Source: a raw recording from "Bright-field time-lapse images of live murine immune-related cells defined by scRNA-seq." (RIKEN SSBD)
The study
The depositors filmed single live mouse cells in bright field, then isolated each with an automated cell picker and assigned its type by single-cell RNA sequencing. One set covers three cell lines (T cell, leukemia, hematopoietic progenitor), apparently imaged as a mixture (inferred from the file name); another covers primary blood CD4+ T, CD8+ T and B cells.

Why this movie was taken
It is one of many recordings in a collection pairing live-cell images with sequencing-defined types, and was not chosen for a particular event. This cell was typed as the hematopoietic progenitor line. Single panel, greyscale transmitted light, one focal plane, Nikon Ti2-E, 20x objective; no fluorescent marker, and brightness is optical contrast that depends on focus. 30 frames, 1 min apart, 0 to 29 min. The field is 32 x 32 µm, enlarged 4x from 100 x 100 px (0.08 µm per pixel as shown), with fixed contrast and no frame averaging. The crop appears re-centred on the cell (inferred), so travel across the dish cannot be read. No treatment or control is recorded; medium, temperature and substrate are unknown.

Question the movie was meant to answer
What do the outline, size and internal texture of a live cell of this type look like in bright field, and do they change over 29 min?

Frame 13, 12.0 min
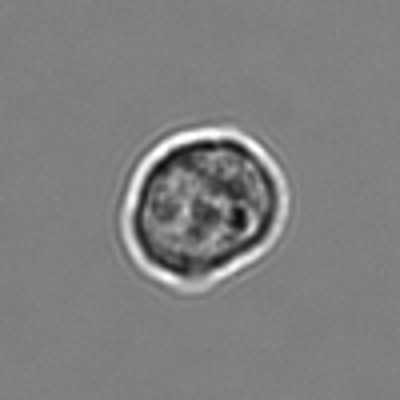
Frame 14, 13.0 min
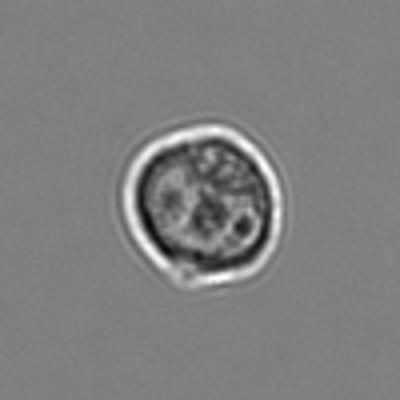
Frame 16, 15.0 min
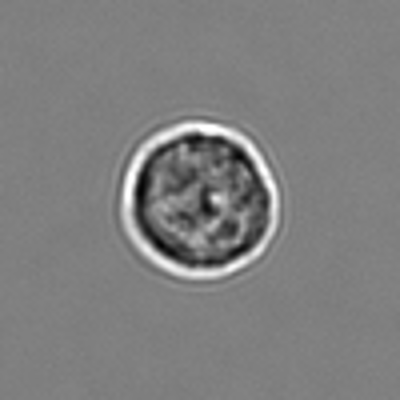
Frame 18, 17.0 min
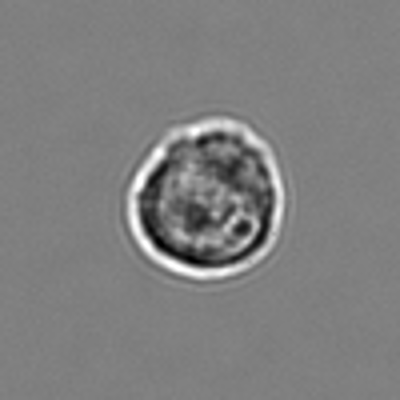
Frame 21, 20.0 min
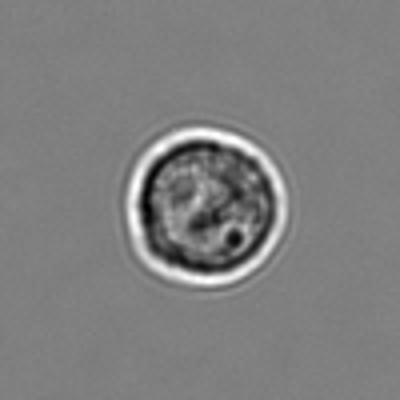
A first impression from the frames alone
Three internal landmarks may form one rigid constellation that turns as a unit. Seen: whenever the ringed body and the far grey patch are both visible (12, 13, 18, 19, 20, 22, 26, 27 and, less clearly, 25 and 29 min), they lie about 5 to 6 µm apart by eye. A dark patch usually sits between them, about 2.5 to 3 µm from the ringed body. The line joining the pair swings by roughly 40° from 19 to 20 min and 30 to 35° from 26 to 27 min, matching the turn of the ringed body. The notes treat the far patch as separate, briefly seen features (a possible nucleolus at 13 min, a lower left patch at 26 min). Inference: these may be one lasting structure. A nearly constant projected spacing would mean that rotation in the second half is mostly about the optical axis, because strong tumbling would shorten it. It would also argue against independent organelle transport. A nucleus with nucleoli, carrying an attached or neighbouring vesicle, is one candidate. Only frames where both bodies are visible count, so there is selection bias.

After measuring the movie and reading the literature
A cell's inner landmarks turn together
In this one small round blood-progenitor cell the visible inner landmarks, a ringed vesicle-like body and two dark patches, keep roughly the same layout for about 19 minutes while the inside of the cell turns by some 170 degrees, though the film cannot say whether the entire cell turns or only its inside.

What cannot be decided comes first. The movie has one focal plane, no dye and an outline that changes within a minute, so the test that would separate turning of the whole cell from turning inside its cortex was tried and gave no signal. The naming of nucleus and nucleoli is untested.

What is seen concerns one cell. A round mouse progenitor cell carries a ringed, vesicle-like body near one edge. The first reader suspected that this body, a dark central patch and a far grey patch form one structure that turns as a unit. With the body masked, the remaining texture's own best rotation between consecutive frames agrees with the body's turn within 20° in 16 of 19 pairs, 17 of 19 with a wider mask; shuffled turns give 7-8 and the same masks on five other cells give 3-6 of 19. Frames rotated by the body's angle and averaged bring out both patches, a bright oval and a dark cap; halves agree and random rotations erase them. Templates made only from frames more than 4 min away recover the body's angle within 20° in 17 of 20 frames, and 18 of 20 score above every other-cell and mirror-image fit. The interior turns about 170° net, mostly counterclockwise on screen, with reversals.

Several measurements narrow the claim. Spacing is only slightly more constant than chance (SD 0.53 µm; 5th percentile of null 0.56) and is insensitive to modest tilt; it is the same face persisting at 12-16 min lag that argues for turning about the optical axis. The far patch is strong in the eight clear listed frames (p = 0.0015) but only marginal in the ten unlisted ones (p = 0.049). Frame 18 does not match. The body slips about 20° relative to the rest, so the unit is nearly, not exactly, rigid. Seven of the first ten frames do not match. The outermost and innermost zones add no evidence.

Independent transport of the body round a still interior is unlikely. Turning of the whole cell is simplest; internal turning is not excluded. Alignment and averaging did not create the result, since masked and leave-out tests keep it, but a single plane cannot show 3D rigidity.

The layout appears in 0 of 5 other movies. Turning as a unit is clear in 1 of 5, plate7_20, and borderline in 1.

The record reports nothing of the kind and no paper was found. The nearest opened paper, PMC5349612, tracks internal granules turning with rolling HL-60 cells under flow. What is left is a slow, reversing turn with no flow recorded: an ordinary kind of event, useful as a warning that much minute-to-minute texture change in this cell is rotation.

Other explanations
1. Nucleus, body and nearby cytoplasm rotating inside a cortex that does not turn, about 0.2: compatible with an outline that does not follow the turn; needs most of the cytoplasm to follow, since the dark cap and outer annulus turn too. Not excluded.
2. Independent transport of the ringed body round a still interior, about 0.03: contradicted by the body-masked tests. The slow 20° slip may be a small independent movement or registration error.
3. Chance dark patches plus frame selection, about 0.04 for the layout as a whole: spacing alone is nearly compatible with this, and the far patch in the ten unlisted frames is only p = 0.049. The masked whole-interior tests do not depend on choosing frames or patches.
4. Artefact of projection, averaging or cropping, about 0.03: averaging after alignment on the body would create the body's ring, but the far and central patches were outside the alignment target, survive in split halves and leave-out templates, and vanish with random rotation. Mask geometry alone gives 3-6 of 19 in other cells. Recentring and 4x enlargement cannot rotate texture. One focal plane is a projection, so depth motion, patch size and true 3D rigidity are not read.
5. Strong 3D tumbling from 10 to 29 min, about 0.04: would lose the pattern. Before 10 min it is possible, as 7 of 10 frames do not match.

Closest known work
PMC5349612 (passages read), the nearest: HL-60 leukemia cells rolling under flow, with intracellular scattering granules used as markers that rotate with the cell. Same: internal markers keep their pattern and report turning of a blood-lineage cell. Differs: imposed flow, dark field, rolling over a surface, seconds. What is left as new: a spontaneous-looking, slow (minutes), reversing turn about the optical axis in an unlabelled progenitor cell, with no flow recorded.
PMC11536124 (passages read): suspended K562 and T cells spun on their axis in droplets for tomography; imposed rotation, fluorescence.
PMC3236752 (passages read): magnetically driven rotation of suspended cancer cells.
PMC10942803 (passages read): its introduction cites rotation of cytoplasm, nucleus and whole cell as known; its own data are organelle positions in adherent myoblasts.
PMC12521481, PMC5323858 (abstracts only): label-free tomography of rolling or rotated cells.
Nuclear rotation in adherent cells is recalled from memory; searches returned no primary paper and a guessed id was not open.

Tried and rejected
Spacing constancy as the main test: weak against its null. Outline rotation to separate whole-cell from internal turning: no signal at either angle. Uniform chance (about 2 of 19) as the null for pair agreement: too generous because many turns are small; replaced by shuffled turns, 7-8 of 19. Frames 1-10: only 5, 8 and 10 exceed the nulls. Consistency within 1.1 µm of the axis: 0.47, equal to the jitter null maximum; annulus 4.6-5.4 µm (dark edge): 0.32, also equal to its null maximum, so neither supports co-rotation. Peak correlation height across other cells: not discriminating, replaced by the inner/outer test.

